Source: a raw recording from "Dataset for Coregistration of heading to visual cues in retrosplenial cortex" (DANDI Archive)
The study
Awake mice are head-fixed under a two-photon microscope inside an air-floated circular chamber with visual cues on its wall. A motor turns the chamber and the mouse walks along, so its heading relative to the cues changes while its head stays still. The authors study how retrosplenial cortex relates heading to visual landmarks.

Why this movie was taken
It is one of many recordings made to measure activity across headings; nobody chose it for what it shows. Male mouse SKKS100 (Slc17a7-Re driver: Slc17a7-Cre, TITL-GCaMP6s) expresses GCaMP6s, brighter when a neuron fires, in excitatory neurons; cell bodies and neuropil are imaged. One fluorescence panel, 1.82 µm per pixel. The clip lasts 53.7 s (180 frames, about 0.3 s apart; the file's rate field conflicts with the timing used). The chamber is still from 0 to 3.8 s, then turns at about 19 degrees/s from 3.9 s to the end, returning to the starting heading at 22.9 and 41.7 s. Whether the lights were on is not recorded. Three raw frames are averaged per frame, pixels binned 2x2 and lightly smoothed, with fixed contrast; motion and bleaching are uncorrected, and the view may be rotated or mirrored.

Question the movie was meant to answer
Does fluorescence in retrosplenial neurons change with chamber rotation or heading, and if so, where and when?

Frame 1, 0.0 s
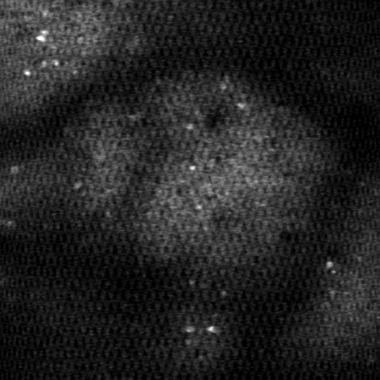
Retrosplenial cortex is where visual landmarks meet the brain's sense of direction. In other work, its excitatory neurons receive visual cortical input and heading signals from the anterior thalamus, and some fire preferentially at particular headings. Here those neurons carry GCaMP6s: spikes open calcium channels, calcium binds the sensor, and fluorescence rises within a few hundred milliseconds and decays over a second or more, so brief bursts appear smeared. Because the head stays fixed, the semicircular canals report almost no turning; any heading signal must come mainly from moving cues, walking or internal estimates. The coming rotation tests whether neurons respond to motion itself or reappear at the same heading on successive laps.

The chamber is now still, so this is a resting baseline. Diffuse sensor signal fills the central tissue and two opposite corners, probably neuropil of intermingled dendrites and axons, while a few compact bright spots, clustered in one corner and scattered elsewhere, are probably cell bodies. They may be firing or simply rich in sensor; one frame cannot tell. Most neurons do not stand out from the neuropil, consistent with sparse activity or dim resting GCaMP6s. The broad dark bands are probably shadows of surface vessels, and the small dark hole in the central tissue probably a penetrating vessel, so silence there means little.

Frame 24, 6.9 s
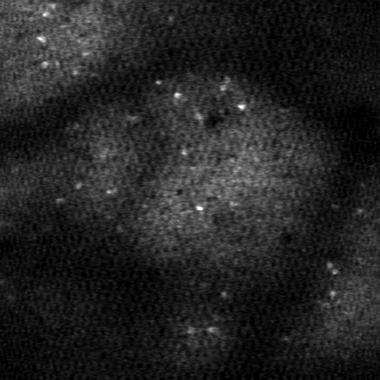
Individual retrosplenial neurons are taking turns being active, and this turnover began before the chamber moved. A lateral neuron, across a vessel shadow from the central tissue, brightened steeply between 0.6 and 1.5 s and faded from about 3.6 s. Two neurons at the edge of the central tissue were bright by 2.4 s, the inner one becoming the brightest there, and a deeper central neighbour peaked near onset. A small central cell flashed at 3.9–5.4 s, but it too was already rising at 3.3 s. All have since dimmed. Their seconds-long signals probably reflect repeated spiking smeared by slow GCaMP6s decay, and rotation cannot have started them.

After onset the neuropil brightens by about 10% at 4.5–4.8 s and returns by 5.7 s, a brief change that could be a weak shared response or slight movement. One central neuron flashes at 5.7 s while the tissue is still. Two cells visible in the first frame but dim by onset, one near the penetrating vessel and one central, have climbed steadily since about 4.5 s and are bright about 57 degrees from the starting heading. Cells in the corner cluster dimmed during rest and some have partly recovered. Such reversals show that bright spots are not simply sensor-rich cells, although a slow change of depth could also exchange one set for another. No large population-wide jump follows onset, and the coming laps can test heading.

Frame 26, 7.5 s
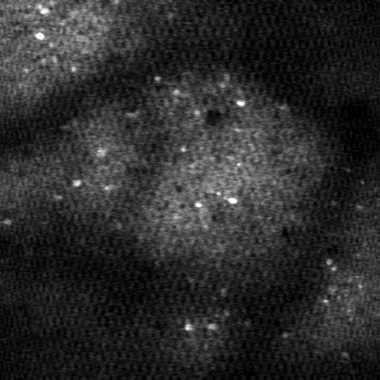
One central neuron brightens strongly, but the brain moves at the same moment, so a burst of spikes is only one of two explanations. This is its second rise: it had flashed at 5.7 s in still tissue, which is better evidence of calcium entry, and was still partly bright at 6.9 s before climbing at 7.2 and 7.5 s. A faint thread beside it may be a calcium-filled dendrite. The climb within about 0.6 s fits GCaMP6s integrating closely spaced spikes, yet over those same frames the tissue jumps by about 5–6 µm and the surrounding neuropil brightens by roughly a quarter.

This is the first large displacement of the recording, and it probably comes from walking, since the tissue barely moved while the chamber was still. A corner-cluster cell strengthens with the jump while the inner edge neuron keeps fading, so the plane and perhaps activity are both changing.

The heading is now about 68 degrees, against about 34 degrees at the earlier flash. If the neuron is heading-tuned, it should brighten again near 26 and 45 s; bursts this early cannot separate tuning from walking or spontaneous firing.

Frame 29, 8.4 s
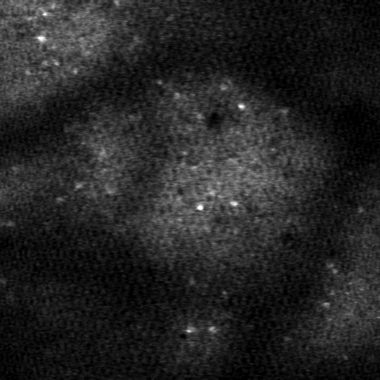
The central neuron is losing its calcium signal, probably because its burst has ended and calcium is being pumped out, while its bright neighbour stays almost unchanged. Its cell body dims at each step from 7.5 to 8.4 s. Meanwhile a beaded process leading away from it becomes clearer, its far end brightest at 7.8–8.1 s, then nearly vanishes. That alignment strengthens the dendrite reading, although the far spot could be another small cell. Spikes invade dendrites within milliseconds, so this late, distant brightening is better explained by the tissue moving through focus than by a slowly travelling signal.

Over the same second the brain settles back by about 5 µm after its jump, and the neuropil dims with it. Cells in the lateral tissue and both corner groups also dim, again suggesting focal movement rather than coordinated silencing. At about 86 degrees, the neuron's fading is compatible with leaving a preferred heading, but does not show tuning.

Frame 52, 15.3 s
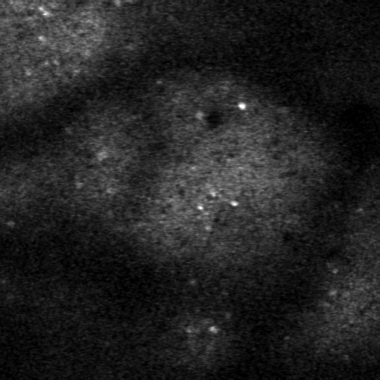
The brain makes two more sudden movements here, and they probably explain why several retrosplenial neurons appear to rise and fall together. Two central neighbours and the bright cell near the penetrating vessel weaken by 9.6–11.1 s, then recover at 11.4–11.7 s, and the pair brightens again at 14.7 s. Both recoveries come as the tissue jumps by about 4 µm and the neuropil brightens by roughly a fifth. After the first, the neuropil is back to its earlier level within about a second, faster than GCaMP6s would usually clear. Shared input could add to these rises but is not needed.

Other changes follow the jumps less closely. The bright vessel-side cell is already recovering at 13.5 s and stays strong to 15.3 s. A rounder cell on the opposite side of the vessel, first clear near 6 s, drops out at 9.3–9.9 s and is back by 10.5 s. One of two neighbouring cells far from the vessel fades while its partner persists, which fits its calcium being cleared.

The flaring neuron is bright near 145 degrees and again at 205–217 degrees. That weakens the idea of a single preferred heading near 68 degrees, although both returns coincide with movement. Rotation still drives no population-wide response that can be separated from movement.

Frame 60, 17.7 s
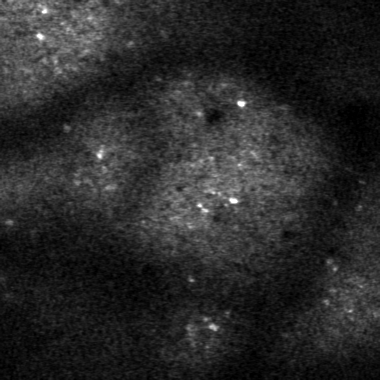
The tissue probably moves out of and back into focus here, with at least one neuron's calcium rise on top. The central pair, the rounder cell beside the vessel, the lateral cell and both corner groups fade together by 16.5 s, while the neuropil loses its fine grain. Most return by 17.7 s, when cell bodies and texture sharpen across the field and the tissue has jumped by about 5 µm. Spiking cannot sharpen tissue texture, so this weakens shared input as the reason for the earlier joint dips; walking probably moves the brain.

One central neuron is less easily explained this way: it climbs from 16.8 s and is already bright at 17.1–17.4 s, before most of that jump and while the lateral and corner cells are still weak, so it is probably firing again. The beaded row leading to it is clear at 17.7 s, consistent with a dendrite lying in the plane. A spot strengthening beside its neighbour could be a process or another cell.

The bright vessel-side cell persists throughout. It was dim for most of the rest period, so high sensor content alone does not explain it; activity sustained over a broad range of headings, or a plane that now suits it better, could. Near 262 degrees, the widespread brightening is not evidence of heading tuning.

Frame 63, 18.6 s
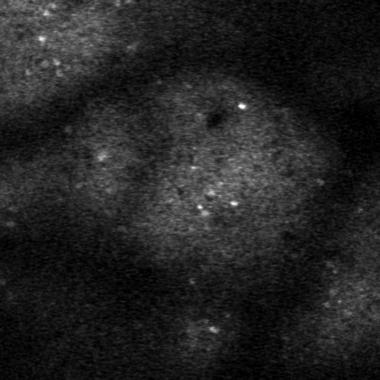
The brain is probably settling back after its latest jump, so the sampled neurons are changing more than their firing is. From 17.7 to 18.6 s the tissue slides about 4 µm back toward its earlier position, and the neuropil dims with it. The lateral cell blurs, the rounder vessel-side cell and the lower groups weaken, and a small central spot and several cells in the bright corner cluster become distinct. Such simultaneous losses and gains are expected when a walking mouse's brain moves, though the new central spot, visible from 18.0 s, could also be firing.

The central neuron that was bright at 17.4 s dims stepwise, as clearing calcium would make it do, but focus probably contributes. Its neighbour and the bright vessel-side cell hold up better.

The beads leading to the fading neuron disappear while the far spot remains, broader and rounder. This weakens the dendrite reading and favours a separate cell there. Near 279 degrees, nothing here points to heading tuning.

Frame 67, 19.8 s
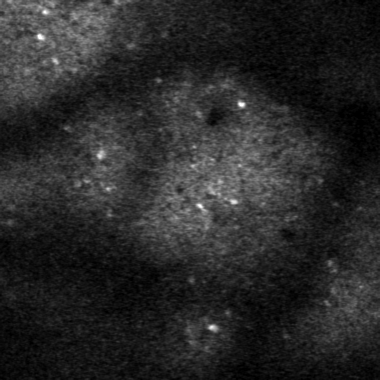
Another brain movement probably dominates this interval, carrying neurons and their fine processes out of the imaging plane and back within about a second. From 18.9 to 19.2 s the central pair, lateral cell and rounder vessel-side cell fade together as the neuropil loses its grain. They return by 19.8 s with slight displacement, too coordinated with the loss of texture to need shared firing. The persistent vessel-side cell dims only modestly, as a brighter or deeper-extending cell body might.

The recovered plane shows more of the cells' processes. The beads again link the neuron that flared earlier to its far spot, which is no longer distinctly round. This revives the dendrite reading I had discounted, though a separate cell remains possible. The spot beside its neighbour now joins a thin curving thread, so it is more likely a process than another cell.

The lateral cell is brighter than at 18.6 s, and small spots emerge near it, but refocusing could explain both. Near 301 degrees, heading tuning remains unshown.

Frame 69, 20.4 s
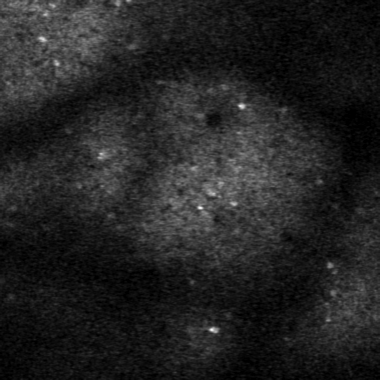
The brain is probably shifting again under the walking mouse, so the focal plane is returning to roughly the depth seen near 18.6 s. The tissue moves slightly in one direction, and the same combination recurs: the lateral cell spreads and then dims, the rounder vessel-side cell fades, and the beads leading to the earlier-flaring neuron vanish. The curving thread beside its neighbour also fades, leaving a compact spot. That repeat is easier to explain by depth than by the same neurons falling silent together twice.

The far spot again stands out alone, compact at 20.1 s and a broader patch by 20.4 s, while the flaring neuron dims. This favours a separate cell body slightly above or below the beads, which may still be a dendrite, though calcium clearance could add to the neuron's dimming. Several cells in the lower corner group become more distinct, probably by entering focus.

Near 313 degrees, nothing indicates heading tuning.

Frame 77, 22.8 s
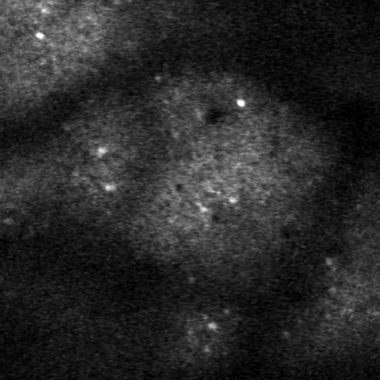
As the chamber completes its first lap, two lateral neurons and the cell near the penetrating vessel are probably gaining calcium while the brain keeps moving through focus. The central neurons fade by 21.3–21.6 s, partly recover at 21.9 s and weaken again at 22.5 s, which favours another focal excursion. The lower of the two lateral neurons barely shows at 20.7 s but becomes clear by 21.6 s and stays visible through the second central dip. The other lateral neuron and the vessel-side cell also strengthen. Persistence through that dip suggests renewed spiking, although a tilting plane could favour these cells.

The final step is less specific: by 22.8 s the tissue has jumped about 6 µm and sharpened, and a corner-cluster cell, both lateral cells and one central cell brighten together, so refocusing probably adds to them.

The heading is now about 359 degrees. Both lateral neurons were also bright at this heading late in the rest period, a first hint of repetition. It is weak, because the lower one rose and fell then while heading stayed fixed, and movement now adds to both. The vessel-side cell, by contrast, was dim for most of that rest, which argues against tuning to this heading.

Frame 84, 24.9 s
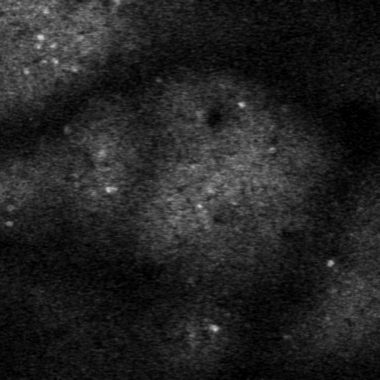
As the second lap begins, the brain is probably sliding to another depth again, while a few neurons may also be clearing calcium. Sharpest focus comes at 23.1–23.4 s, when the central pair, the beads and the upper lateral cell all brighten. Most then fade together by 24.3 s as the tissue slides back. Meanwhile several corner-cluster cells, a cell at the edge of the opposite corner tissue and, by 24.6 s, a spot on the far side of the central tissue become distinct, as expected if new cells enter the plane.

One central neuron, barely visible at 22.8 s, appears at 23.1 s and stays bright at 23.4 s while its neighbours weaken. It then disappears by 24.3 s, so a brief burst is possible.

The persistent vessel-side cell now dims more than in earlier focal excursions while the lower lateral cell holds up, so calcium clearance may contribute. At this heading, about 38 degrees, it was strengthening on the first lap rather than fading, which argues against stable heading tuning.

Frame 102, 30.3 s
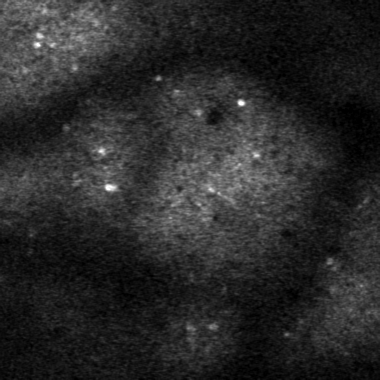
Two neurons at the edge of the central tissue and the bright vessel-side cell probably fire in sequence, while brain movement again reshapes the plane at the end. The edge neurons strengthen from about 26.4–27.6 s, peak together at 28.5–28.8 s and are fading by 30.3 s, as calcium would after a burst. They sit exactly where the pair bright around rotation onset did, so the same two cells have probably become active together again, now about 107 degrees from the starting heading rather than 0–30 degrees.

The vessel-side cell stays weak until 28.5 s, then nearly triples its contrast in one 0.3 s step, near 112 degrees, while the tissue does not shift sideways and the edge pair holds steady. That favours renewed spiking. Several fainter central cells appear in the same step, so shared input or a small axial movement may contribute.

From 30.0 s movement dominates: the tissue jumps about 5 µm, and the upper lateral cell, rounder vessel-side cell, several corner cells and a thin, dendrite-like central process sharpen together.

The central neuron that flared near 68 degrees shows no matching rise around 26 s. This further weakens that tuning idea, though it may have been out of plane. The edge neurons offer a new test near 47 s.

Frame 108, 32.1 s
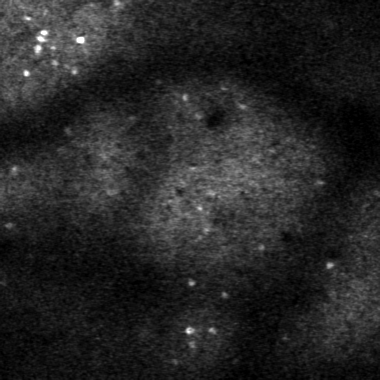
The imaging plane has probably moved to a different depth, the clearest such exchange so far. From 30.3 to 31.2 s the tissue drifts slowly and several corner-cluster cells emerge, while the vessel-side cell begins to dim. At 31.5 s the displacement abruptly reverses by about 7 µm. Both lateral neurons lose roughly a third of their contrast in that step and almost vanish by 32.1 s, somewhat faster than GCaMP6s usually clears. Meanwhile more corner cells appear, the lower group strengthens, and new cells show at the lateral edge and below the central tissue. In the corner cluster and near the edge neurons, cells a few micrometres from earlier ones take their place, which spiking cannot explain. Part of this set was also visible in the first frame. The penetrating vessel's dark profile changes too, so movement during walking is the likely source.

One corner neuron keeps climbing from 31.2 to 32.1 s and stays very bright. Such a rise over about a second outlasts the jump, so a burst may add to its refocusing. At about 176 degrees, the lost neurons cannot be called silent, so comparison with the first lap is unreliable here.

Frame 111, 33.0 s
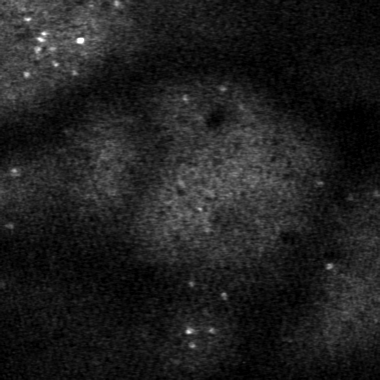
The imaging plane probably stays near the depth reached at 31.5 s and slips slightly further, so these retrosplenial neurons look quieter without necessarily firing less. Cells near the penetrating vessel, along the lower edge of the central tissue and in the corner cluster weaken by 33.0 s, and the surrounding neuropil dims with them. Sparse bursts ending in separate cells would not dim the neuropil, although a broad drop in activity could. A cell at the upper edge of the central tissue instead becomes clearer, and one in the lower group becomes more compact, which favours a small focal change.

The very bright corner neuron holds its signal while several neighbours dim. Sustained firing is possible, but so are high sensor content and a signal too bright for the display to show modest changes.

The lateral neurons remain lost near 193 degrees. One stood out around this heading on the first lap, but its absence now probably reflects depth, so it is not evidence against tuning.

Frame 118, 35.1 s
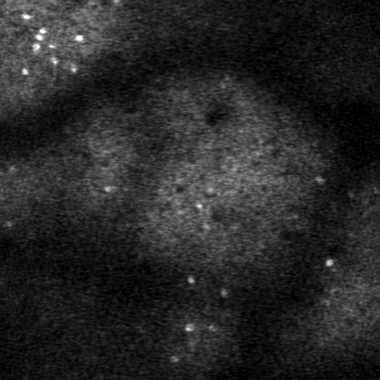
Within a largely stable imaging plane, one retrosplenial neuron probably begins a modest calcium rise before another brain movement changes the sample. It lies across the vessel shadow from the main central tissue, within about a micrometre of where the lost lower lateral neuron was, so it is probably that cell. It hardly stands out at 33.0–33.9 s, appears at 34.2–34.5 s, persists at 34.8 s and is brighter by 35.1 s. Its first rise comes while the tissue barely shifts and most corner cells hold steady, which favours calcium entry. Focus may still contribute, because a cell near the penetrating vessel fades over the same frames and, in the lower group, one cell is lost as another emerges.

The last step is mostly movement: the tissue jumps about 4 µm, its texture sharpens, and corner cells, a central cell and one below the central tissue brighten together, while a cell at the lateral edge fades. The neuropil recovers too, so its earlier dimming probably reflected focus.

At about 234 degrees, this neuron had not stood out on the first lap, and a single rise that reaches only half its earlier strength cannot show tuning.

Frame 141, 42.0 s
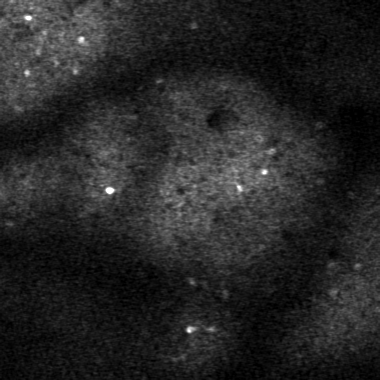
Two retrosplenial neurons probably fire strongly as the second lap ends, which is clearer evidence of activity than the recent focal exchanges. The neuron across the vessel shadow fades by 36.3 s, nearly disappears by 37.2 s, then climbs steeply between 38.1 and 39.0 s and stays very bright to 42.0 s. A central neuron follows almost the same course but has dimmed slightly by 42.0 s, and an elongated neighbour rises from about 40.8 s. The tissue hardly moves sideways from 37.5 to 42.0 s, and the penetrating vessel's profile and a small dark hole nearby change little to 40.8 s, favouring calcium entry over refocusing.

Several central cells seen at 36.3 s fade by 38.4 s, from calcium clearance, focus or both. By 42.0 s, the vessel's profile widens, corner cells are lost and a ring-shaped cell appears, probably with sensor excluded from its nucleus, so the plane has probably crept in depth.

The two strong signals begin near 290–300 degrees and last to about 6 degrees. The shadow neuron lies where the lower lateral neuron did, which was bright at rest and again from the end of lap one. It has therefore been bright at the starting heading three times, but on lap one it dimmed soon after leaving it and on lap two stayed bright past 140 degrees, so stable narrow tuning is unlikely.

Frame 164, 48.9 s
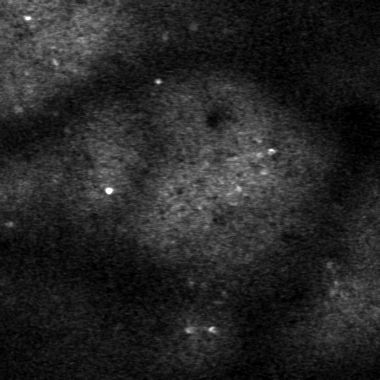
Several retrosplenial neurons overlap in activity here, as two strongly active cells lose calcium and others gain it. The outer edge neuron climbs from about 43 s to a peak at 44.7 s, near 58 degrees, and stays visible to 48.9 s, while a cell on the opposite side of the central tissue, faint from 41.7 s, is bright by 48.3 s. The neuron across the vessel shadow holds to about 45 s, dims by about a third to its lowest at 47.1 s and is very bright again by 48.3 s. The central neuron fades from 45.6 s, recovers partly at 48.0–48.3 s and fades again, and the elongated cell near it declines gradually from 44.7 s.

The dip near 47 s and rebound by 48.3 s are therefore shared, including by the edge and opposite-side cells, so slight focal movement or common input probably contributes. After the rebound the shadow neuron stays bright while the central and elongated cells fade, which fits separate firing better. A corner-cluster cell also fades and brightness swaps between the paired lower cells.

The shadow neuron's brightness past about 50 degrees and again near 137 argues against narrow tuning. The edge pair's test near 47 s is negative: the outer neuron peaks about two seconds early and the inner stays dim, although the altered plane could hide it.

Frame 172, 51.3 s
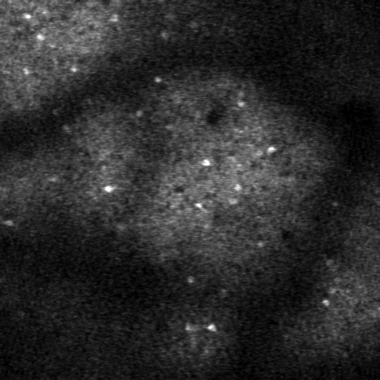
One central retrosplenial neuron probably begins a burst, and then brain movement brings many other neurons into the imaging plane. The neuron hardly stands out at 49.8 s, rises from 50.1–50.4 s and is brighter by 51.0 s, although a nearby central cell dims then. Those opposite changes favour calcium entry, but the penetrating vessel's profile is also changing, so focus may contribute.

The last step is mostly refocusing. By 51.3 s the tissue has moved about 2 µm and its neuropil has brightened and sharpened, and cells in both corner groups, near the vessel and elsewhere in the central tissue become distinct together. Among them are the vessel-side cell and, faintly, the first-lap flaring neuron and its neighbour, back at their old positions after long absence, so at least part of the plane sampled on the first lap has returned. Simultaneous spiking is possible, but spikes alone would not sharpen texture or shift the tissue.

The neuron across the vessel shadow shrinks only modestly and remains bright to about 184 degrees, consistent with continued firing or slow calcium clearance; its final elongation probably reflects the changed plane. The central neuron's rise starts near 167 degrees. A fainter cell appeared at the same spot at 28.8–29.4 s, near 118 degrees; if it is the same neuron, the two headings do not match.

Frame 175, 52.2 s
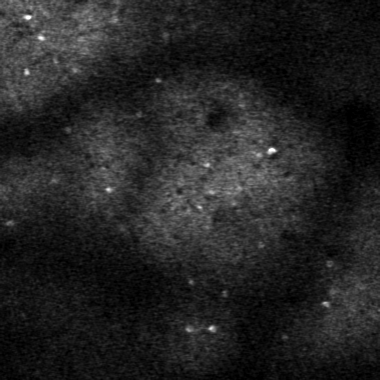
The imaging plane is probably slipping again, removing much of what had just refocused, while one neuron gains signal against the trend. Between 51.3 and 52.2 s most bright central cells fade stepwise, including one beside the penetrating vessel, as the vessel's dark profile broadens. Meanwhile a ring-shaped cell near the lower corner group and faint cells below the central tissue become clearer, and corner-cluster cells change in opposite directions. Such an exchange points to depth more than to shared silencing.

The neuron across the vessel shadow, bright since its rebound at 48.3 s, now drops markedly. Its decline over about 0.9 s could include calcium clearance, but fading alongside its neighbours makes focus an equally good explanation.

On the opposite side of the central tissue, a neuron that has been bright since about 48 s strengthens further by 51.9 s and stays strong. Renewed spiking is plausible, because it rises as its neighbours fade, although it may simply lie better centred in the new plane. At about 201 degrees, neither change shows heading tuning.

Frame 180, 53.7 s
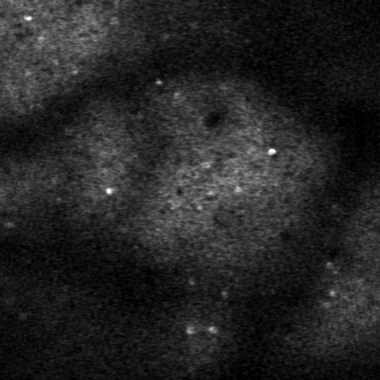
The brain probably dips out of focus once more and partly returns, so most of these retrosplenial neurons are being resampled rather than silenced. Central cells and neuropil grain fade by 53.4 s, then recover together at 53.7 s, when a cell near the upper edge of the central tissue also emerges. The neuron across the vessel shadow weakens and rebounds with that texture, which favours focus over calcium clearance for its earlier drop, though a new burst could add.

Two corner-cluster cells fade over about a second and stay weak while a neighbour remains bright. Calcium may be clearing from them, but exchange between cells in the lower corner group shows that the plane has not fully returned. The strong neuron on the opposite side of the central tissue persists, dipping only briefly.

The recording ends near 229 degrees on an unfinished third lap. It shows sparse, changing activity but no common response to rotation, and uncorrected movement prevents any heading claim.

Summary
In other work, retrosplenial excitatory neurons combine visual landmarks with internal heading signals. GCaMP6s shows their spiking as calcium-driven brightening that decays over seconds. Here activity is sparse: at rest (0–3.8 s) individual neurons already brighten and fade amid nearly constant neuropil. The likeliest bursts come in still tissue: a lateral neuron at 0.6–1.5 s, a central neuron at 5.7 s and again at 16.8–17.4 s, the vessel-side cell at 28.8 s, and two neurons from 38–39 s. One of those two, across the vessel shadow, is probably the same lateral neuron, and stays bright for most of the rest of the movie.

Brain movement, probably from walking, overlays this. The tissue is almost still until 7.2 s, then jumps by about 3–8 µm near 7.5, 11.4, 14.7, 17.7, 19.8, 22.8, 30.0, 31.5 and 35.1 s, usually settling back over about a second. Neuropil brightness closely follows these displacements without delay. Near 31.5 s the plane moves to partly different cells, and at 51.3 s some first-lap cells briefly return. Many apparent changes in activity therefore reflect which neurons were sampled.

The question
Partly. Fluorescence changes in individual neurons of the central tissue, lateral tissue and corner groups, but changes also occur before rotation. Neuropil brightens by about 10% at 4.5–4.8 s, just after onset, then returns. Here that is no larger than later fluctuations, so it is not evidence alone; but in four of five other recordings from this dataset neuropil rises by about 11–37% within roughly a second of onset, so a weak onset response is plausible.

No stable heading tuning is shown. Of about 200 cell-sized spots, only one had closely matching courses on laps one and two, and it did not repeat on lap three. The central neuron that flared near 68 degrees had also flashed near 34 and brightened at 145 and 217, but not near 26 s. The neuron across the vessel shadow was bright from about 290 to 184 degrees late in the movie, but dim over much of that range on lap one. The edge pair brightened at rest, then near 107 degrees; the outer one alone peaked near 58 on lap three. Movement makes lost cells uninterpretable, the third lap is unfinished, and lighting and walking are unknown, so tuning is not excluded.

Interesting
1. The neuron across the vessel shadow is bright at rest, from the end of lap one to about 31 s, and from 38.7 s. It may fire persistently or follow arousal or walking. Confidence in real activity is fairly high, because it rises steeply in still tissue at 0.6–1.5 and 38–39 s. Many laps with running speed and pupil size would separate these.

2. Two sets of cells alternate. The edge pair, a deep central cell and the lateral neuron tend to be bright in mechanically quiet periods (rest, 26–30, 43–50 s), and the vessel-side cell, flaring neuron and its neighbours in periods with jumps. The sets could be ensembles for quiet and active states, or depths reached with different posture. The grouping was noticed afterwards and confidence is low. A calcium-independent marker, depth stack and treadmill tracking would test it.

3. A beaded row links the central neuron to a distant spot at 7.8–8.1, 17.7 and 19.8 s. It could be an active dendrite, or a process passing a separate cell; the spot sometimes remains without the beads. Confidence is low. A high-resolution stack or single-cell dye fill would show whether they connect.

